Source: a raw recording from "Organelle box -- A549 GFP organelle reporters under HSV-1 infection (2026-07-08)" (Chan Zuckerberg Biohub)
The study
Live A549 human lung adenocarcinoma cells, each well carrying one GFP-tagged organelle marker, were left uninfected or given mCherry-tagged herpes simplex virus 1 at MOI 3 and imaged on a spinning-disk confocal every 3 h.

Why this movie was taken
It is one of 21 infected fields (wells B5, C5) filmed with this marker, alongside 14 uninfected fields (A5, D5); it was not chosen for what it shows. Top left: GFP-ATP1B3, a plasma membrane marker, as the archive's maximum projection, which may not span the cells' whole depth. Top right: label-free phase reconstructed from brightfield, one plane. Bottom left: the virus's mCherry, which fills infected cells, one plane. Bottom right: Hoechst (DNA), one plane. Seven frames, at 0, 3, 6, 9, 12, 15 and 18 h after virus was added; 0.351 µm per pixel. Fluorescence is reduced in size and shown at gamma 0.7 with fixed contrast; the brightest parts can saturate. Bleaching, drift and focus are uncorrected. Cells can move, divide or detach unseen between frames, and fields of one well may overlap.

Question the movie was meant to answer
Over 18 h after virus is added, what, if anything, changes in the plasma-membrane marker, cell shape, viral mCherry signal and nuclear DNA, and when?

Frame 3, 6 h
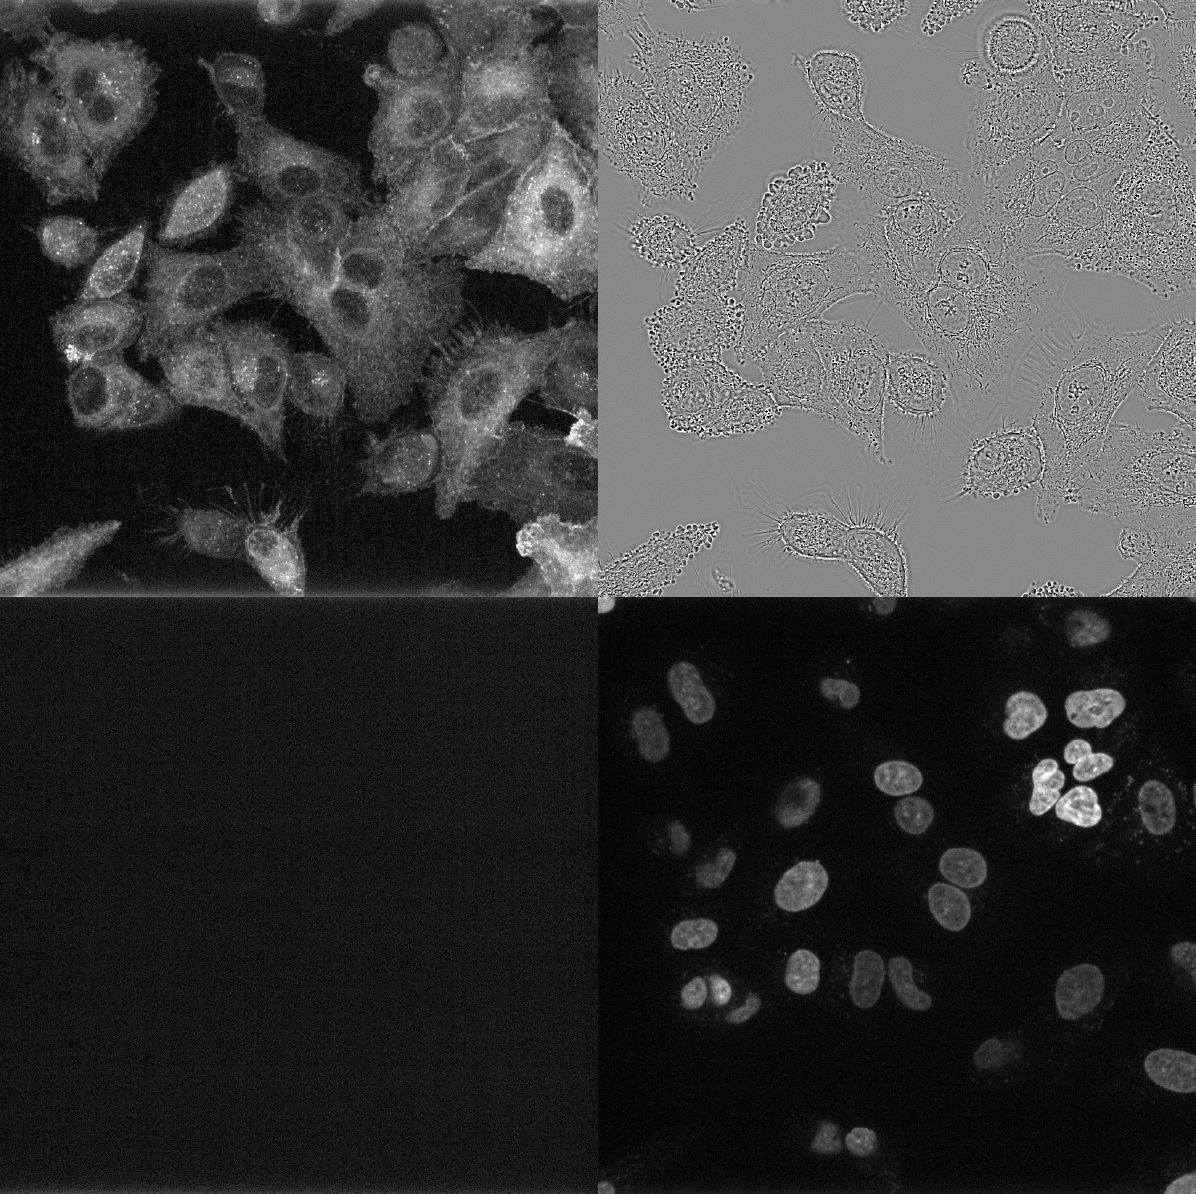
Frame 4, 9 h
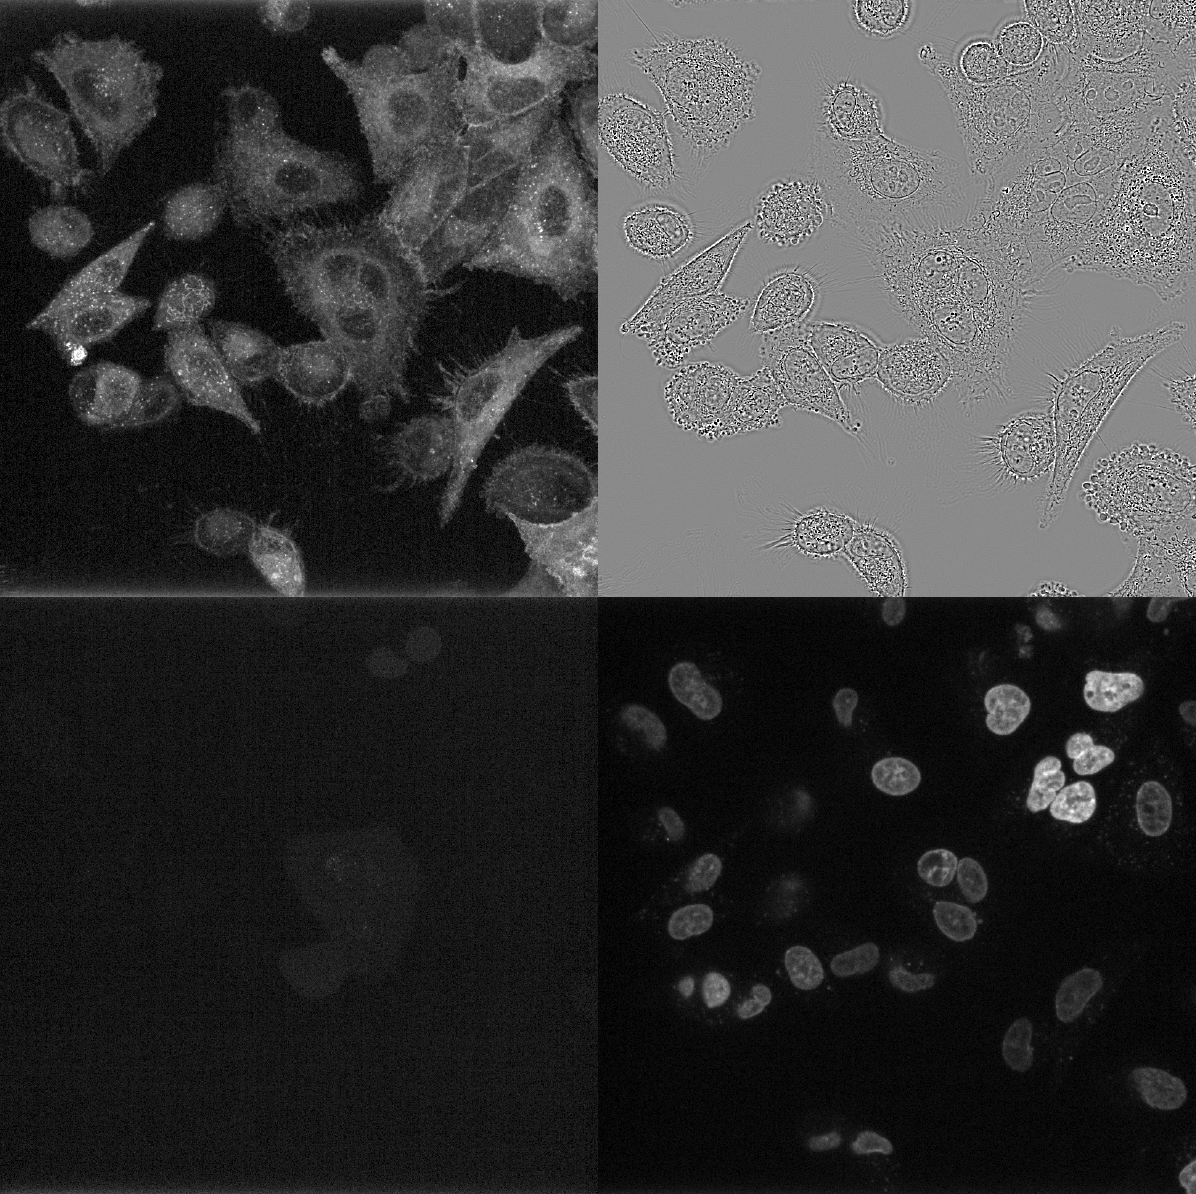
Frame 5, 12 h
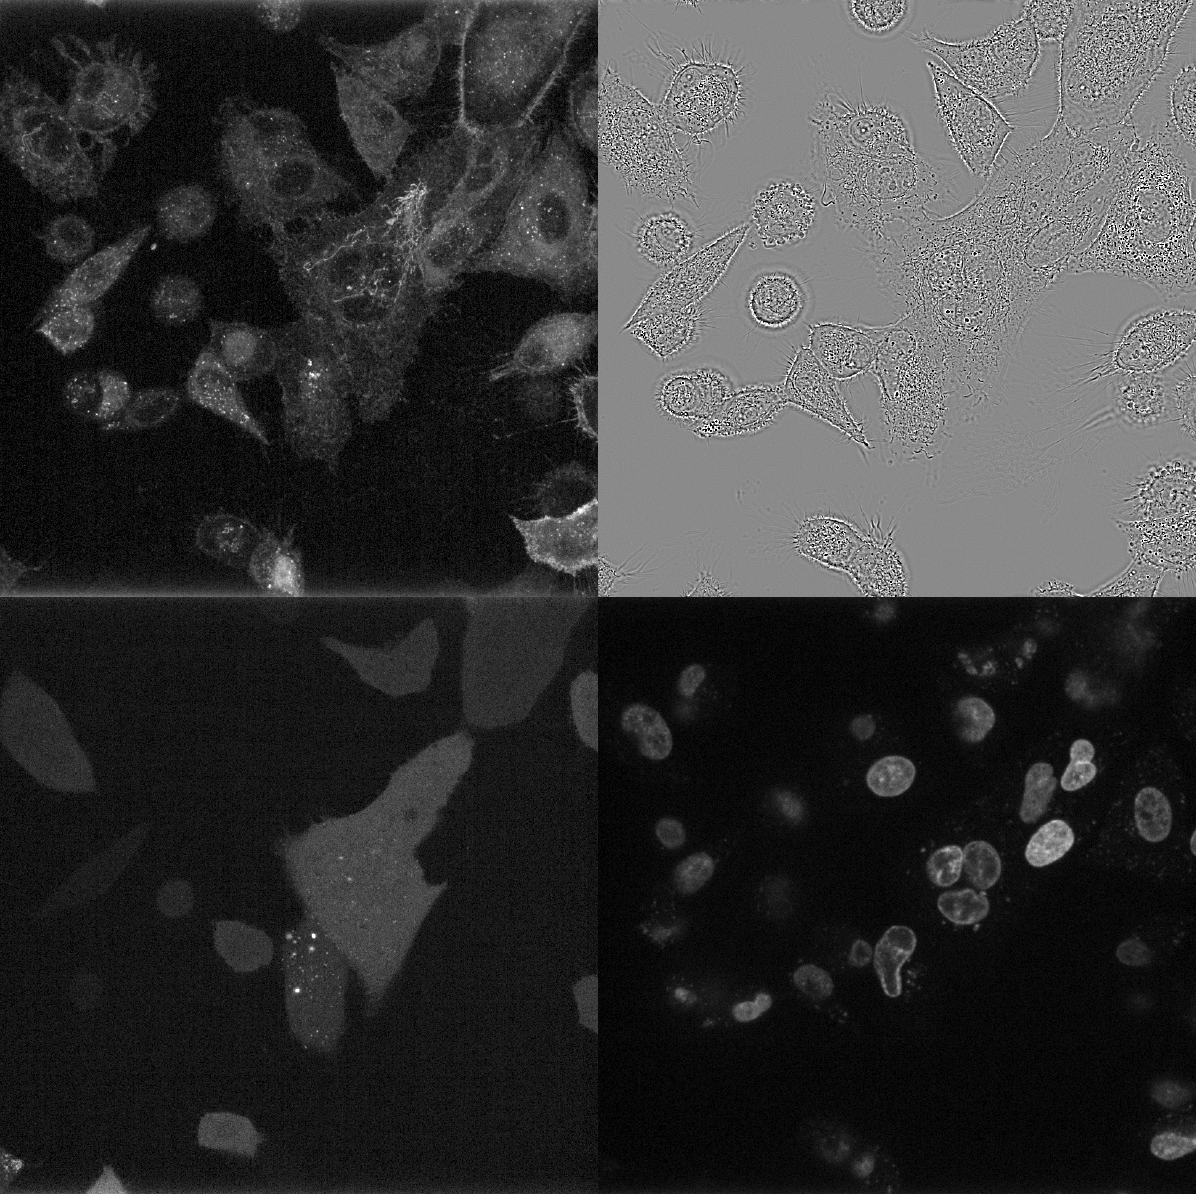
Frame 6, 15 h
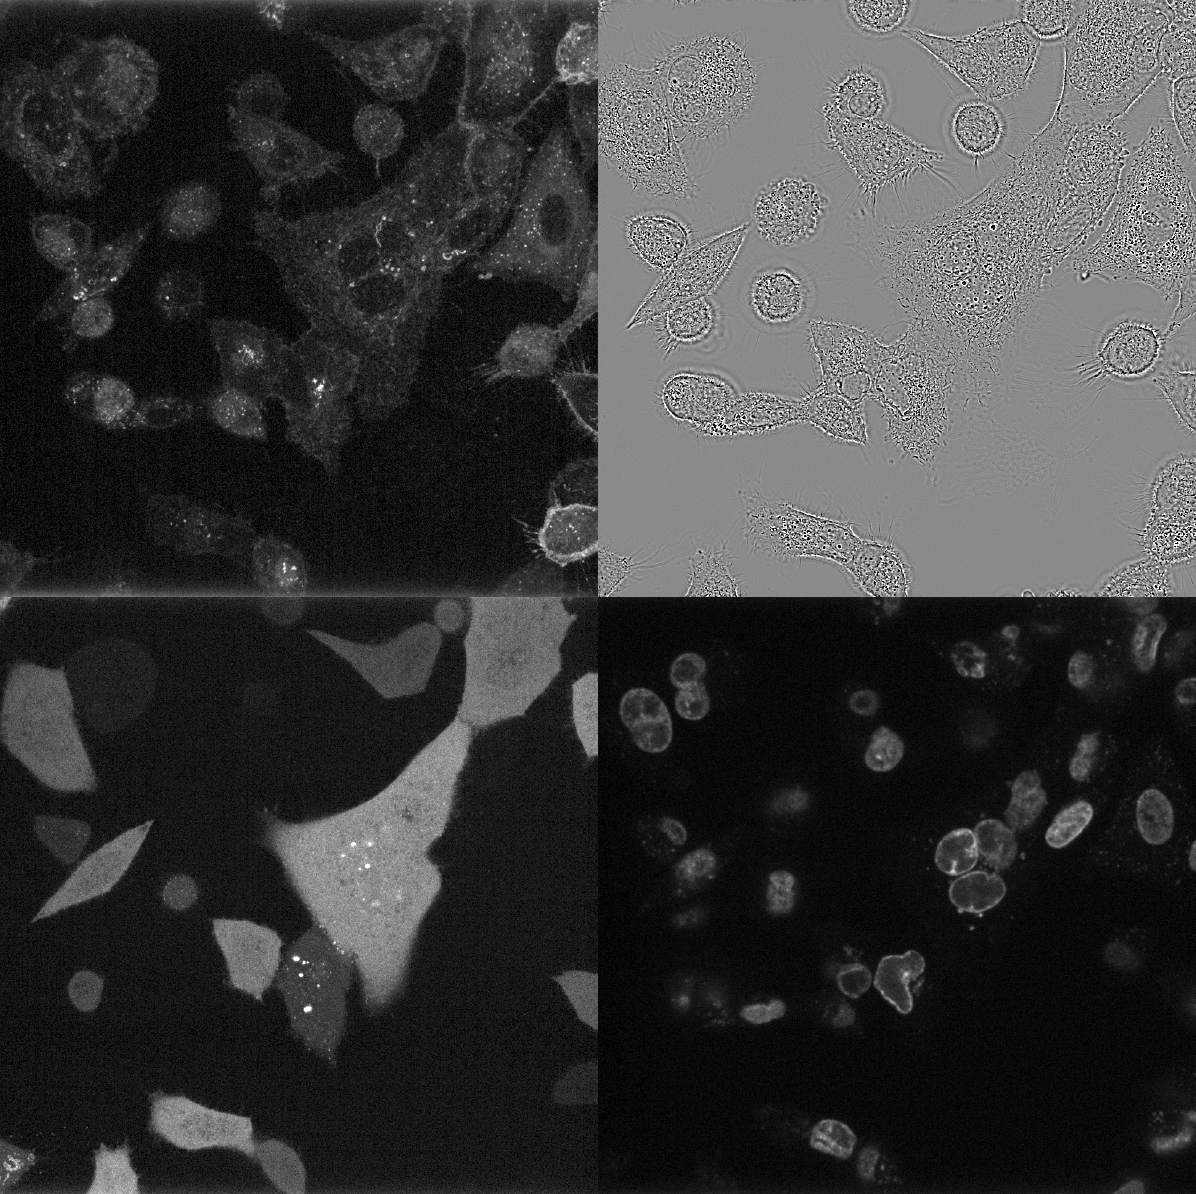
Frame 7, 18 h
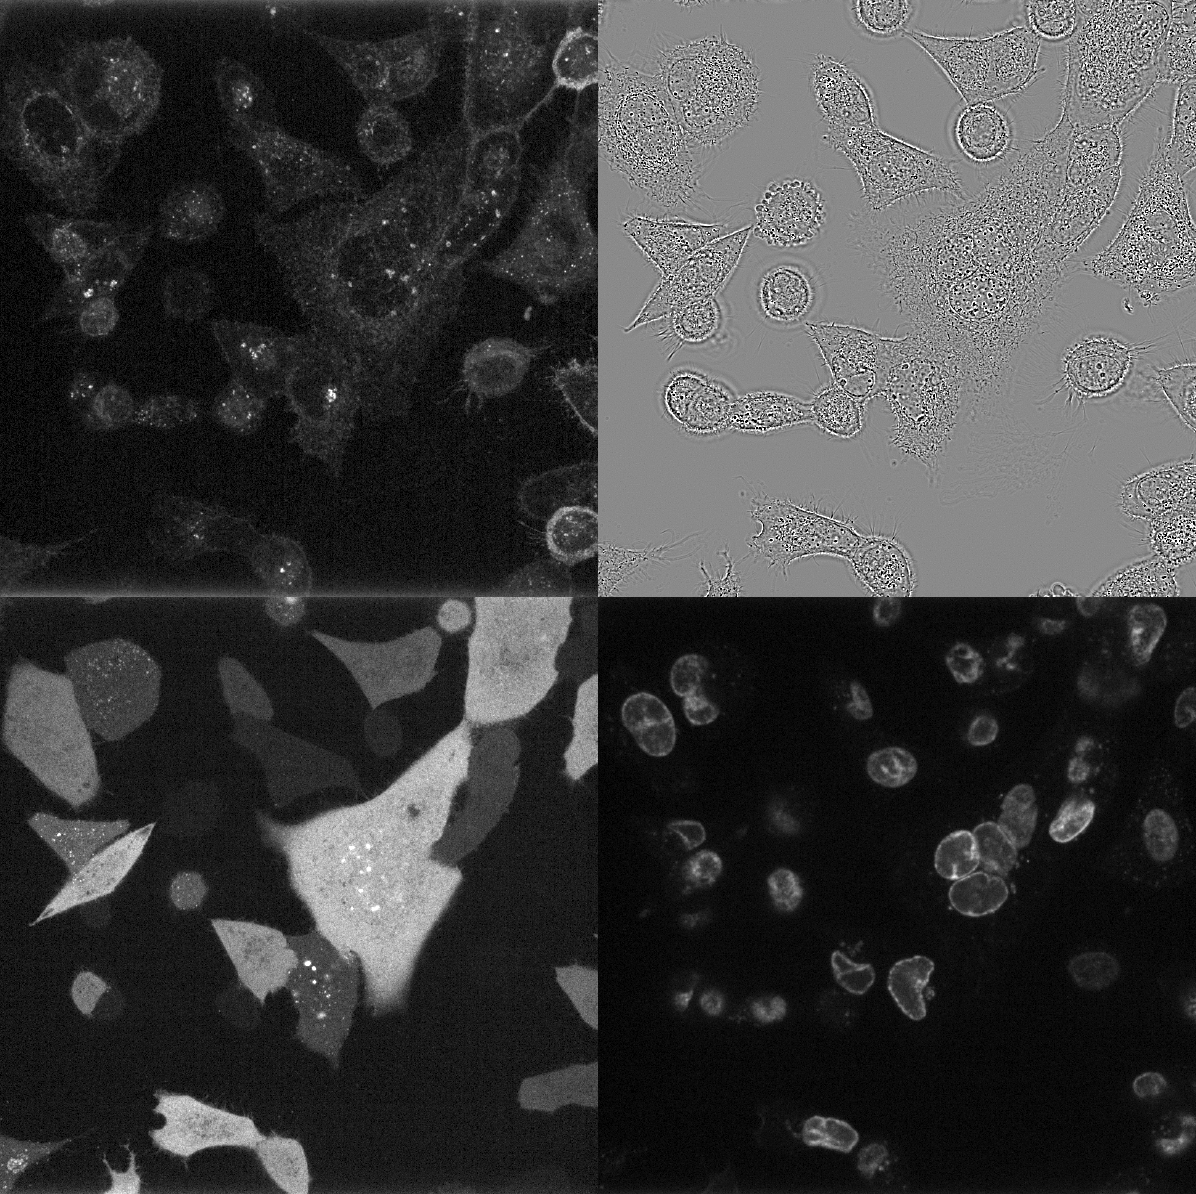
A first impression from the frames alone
Branching ATP1B3 network at a probable fusion boundary breaks into curls and puncta. Seen: at 12 h, as mCherry extends into the arm, a frond-like ATP1B3 network appears there, brighter than the surrounding membrane although ATP1B3 is falling across the field. At 15 h only curls and puncta remain, and by 18 h only puncta. mCherry is even across the same place by 15 h. Inference: this may be the surplus partition between two fused cells, folding and then vesiculating. An alternative is tubular endocytosis or two overlapping cells in the maximum projection. If it is a partition, its breakdown takes several hours and leaves a visible intermediate.

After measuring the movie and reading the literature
Branching membrane network in a herpes-fused cell
A branched network of a membrane marker appears for one frame in one herpes-infected cell that has probably just fused with its neighbour, then gives way to dots; it lies beside the old cell border rather than on it, and smaller networks occur in a few infected cells without visible fusion, so it is more likely an internal membrane system than the dissolving wall, though this was not tested directly.

The tests that would decide this, a surface-access dye, a compartment marker, a z-stack and photobleaching, are not in the data. What follows is one event, with comparison cells.

Between 9 and 12 h a trinucleate, mCherry-positive HSV-1-infected cell appears to merge with a neighbour. At 9 h a jagged ATP1B3 seam separates them and the neighbour has mCherry near background; at 12 h mCherry is continuous and nearly even, and the acquired nucleus has lost over half its Hoechst signal, nearby nuclei less. Fusion is inferred.

In that 12 h frame a branched ATP1B3 network stands out in the arm, with strands around the resident nuclei. It is absent at 9 h, curls and dots at 15 h, dots at 18 h; its pieces shorten, though the bright area barely shrinks at first. The first reader's description holds.

The partition reading fares less well. In position, 87-100% of the frond lies on the acquired cell's side, about 10-15 um from the old border. The network is not closer to that border than to random lines (p=0.80), although a looser 30 px band holds 38% of it against 26% of the area. The frond overlies the donor's bright juxtanuclear ATP1B3, which may partly be cell thickness in the projection. In specificity, tubules occur in infected cells without visible fusion in 3 of 3 other infected movies, only short ones in C5_6. One, B5_0 cell 1, clearly repeats the network-then-dots order (skeleton 15, 181, 45), a second weakly; C5_1 cell A shows the reverse, dots then tubules. No fixed sequence is claimed. Two uninfected movies show none by eye; the automatic counts could not confirm that. An earlier probable fusion in the main cell (6-9 h) left no network at 9 h, but one could have been missed.

Maximum projection could stack a folded or tilted border, ruffles or an overlying cell into apparent branching, and seven frames at 3 h hide the route between states. Continuous mCherry in one plane and a single phase outline make overlap unlikely; they do not show the strands are closed tubules.

An internal tubular compartment is favoured at about 60%, the partition at about 25%. Against the first: this frond has the longest piece measured (60 versus 34-49) and coincides with fusion. The nearest paper opened, PMC8262985, has HSV-1 using recycling membranes retrieved from the surface, and tubulation when fission is impaired, but no ATP1B3 or fusion border. What is left as new is the picture itself, once. No paper accompanies the record, and searches found no report of it.

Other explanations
1. Surplus partition folding and vesiculating (about 25%). For: timing; seam present at 9 h and absent at 12 h; frond lies between acceptor and acquired nuclei; seam already jagged at 9 h. Against: displaced 10-15 um, no enrichment at the seam line, strands far around the acceptor nuclei. Network excess at 12 h (about 39,700) exceeds seam excess at 9 h (about 23,400) despite falling marker, weak because a vertical sheet is underestimated by maximum projection. A partition swept toward the donor nucleus within 3 h is not excluded.
2. Surface invaginations open to the medium (part of what remains, about 10%): cannot be separated from closed tubules without an extracellular dye.
3. Overlapping cells, ruffles or retraction fibres stacked by the projection (about 5%). Against: mCherry continuous in one plane, no second outline in phase, interior branching strands.
4. Focus, bleaching or display artefact (under 2%).
Separately, independent mCherry onset in the arm cell with no fusion at all is under 5%: arm at background at 9 h, nearly matched at 12 and 15 h.

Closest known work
Nearest opened: PMC8262985 (passages). HSV-1 takes its envelope from recycling endocytic membranes recently retrieved from the plasma membrane; loss of CHMP4C causes extensive tubulation of transferrin-receptor endosomes in infected cells. Same: infection and surface-derived internal tubules. Differs: HeLa, tubulation on knockdown, no ATP1B3, no fusion border. Left as new: only the description of a large ATP1B3 network in one just-fused cell, and ATP1B3 tubules in a few infected A549 cells.
PMC7539533 (passages): HSV-1 remodels the cell-surface proteome; the passages returned did not mention ATP1B3.
PMC11265375 (passages): glycoprotein retrieval from the plasma membrane in HSV-1 assembly in neuronal cells; no fusion border in the passages read.
PMC3492727 could not be opened; its relevance is recalled, not tested.
Searches on partition removal after cell-cell fusion returned no such network in titles or abstracts; those papers were not opened. Vesiculation of intervening membrane in other fusing cells is recalled background.

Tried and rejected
Field-wide ridge filter and top-hat component count did not isolate networks: cell edges dominated, and single uninfected frames reach longest pieces of 52. So absence in controls rests on eye, not on a count. The box measure in a check is also non-specific in bright cells: C5_1 cell B scores skeleton 111 already at 6 h. First seam-enrichment test: enrichment 0.7-1.5 depending on shift and width, the 1.5 within 10 px at one shift favouring the partition; it was contaminated by cell-edge pixels, and with edges excluded 10% of network lay within 10 px against 7% of area, 38% against 26% within 30 px, so the network is generally on that side of the cell though not on the line. Automatic nuclear segmentation merged nuclei; hand-placed discs were used. C5_1's trinucleate cell, first taken as a 9-12 h fusion, is already trinucleate at 9 h. Only 4 of 21 infected and 2 of 14 uninfected fields were opened.

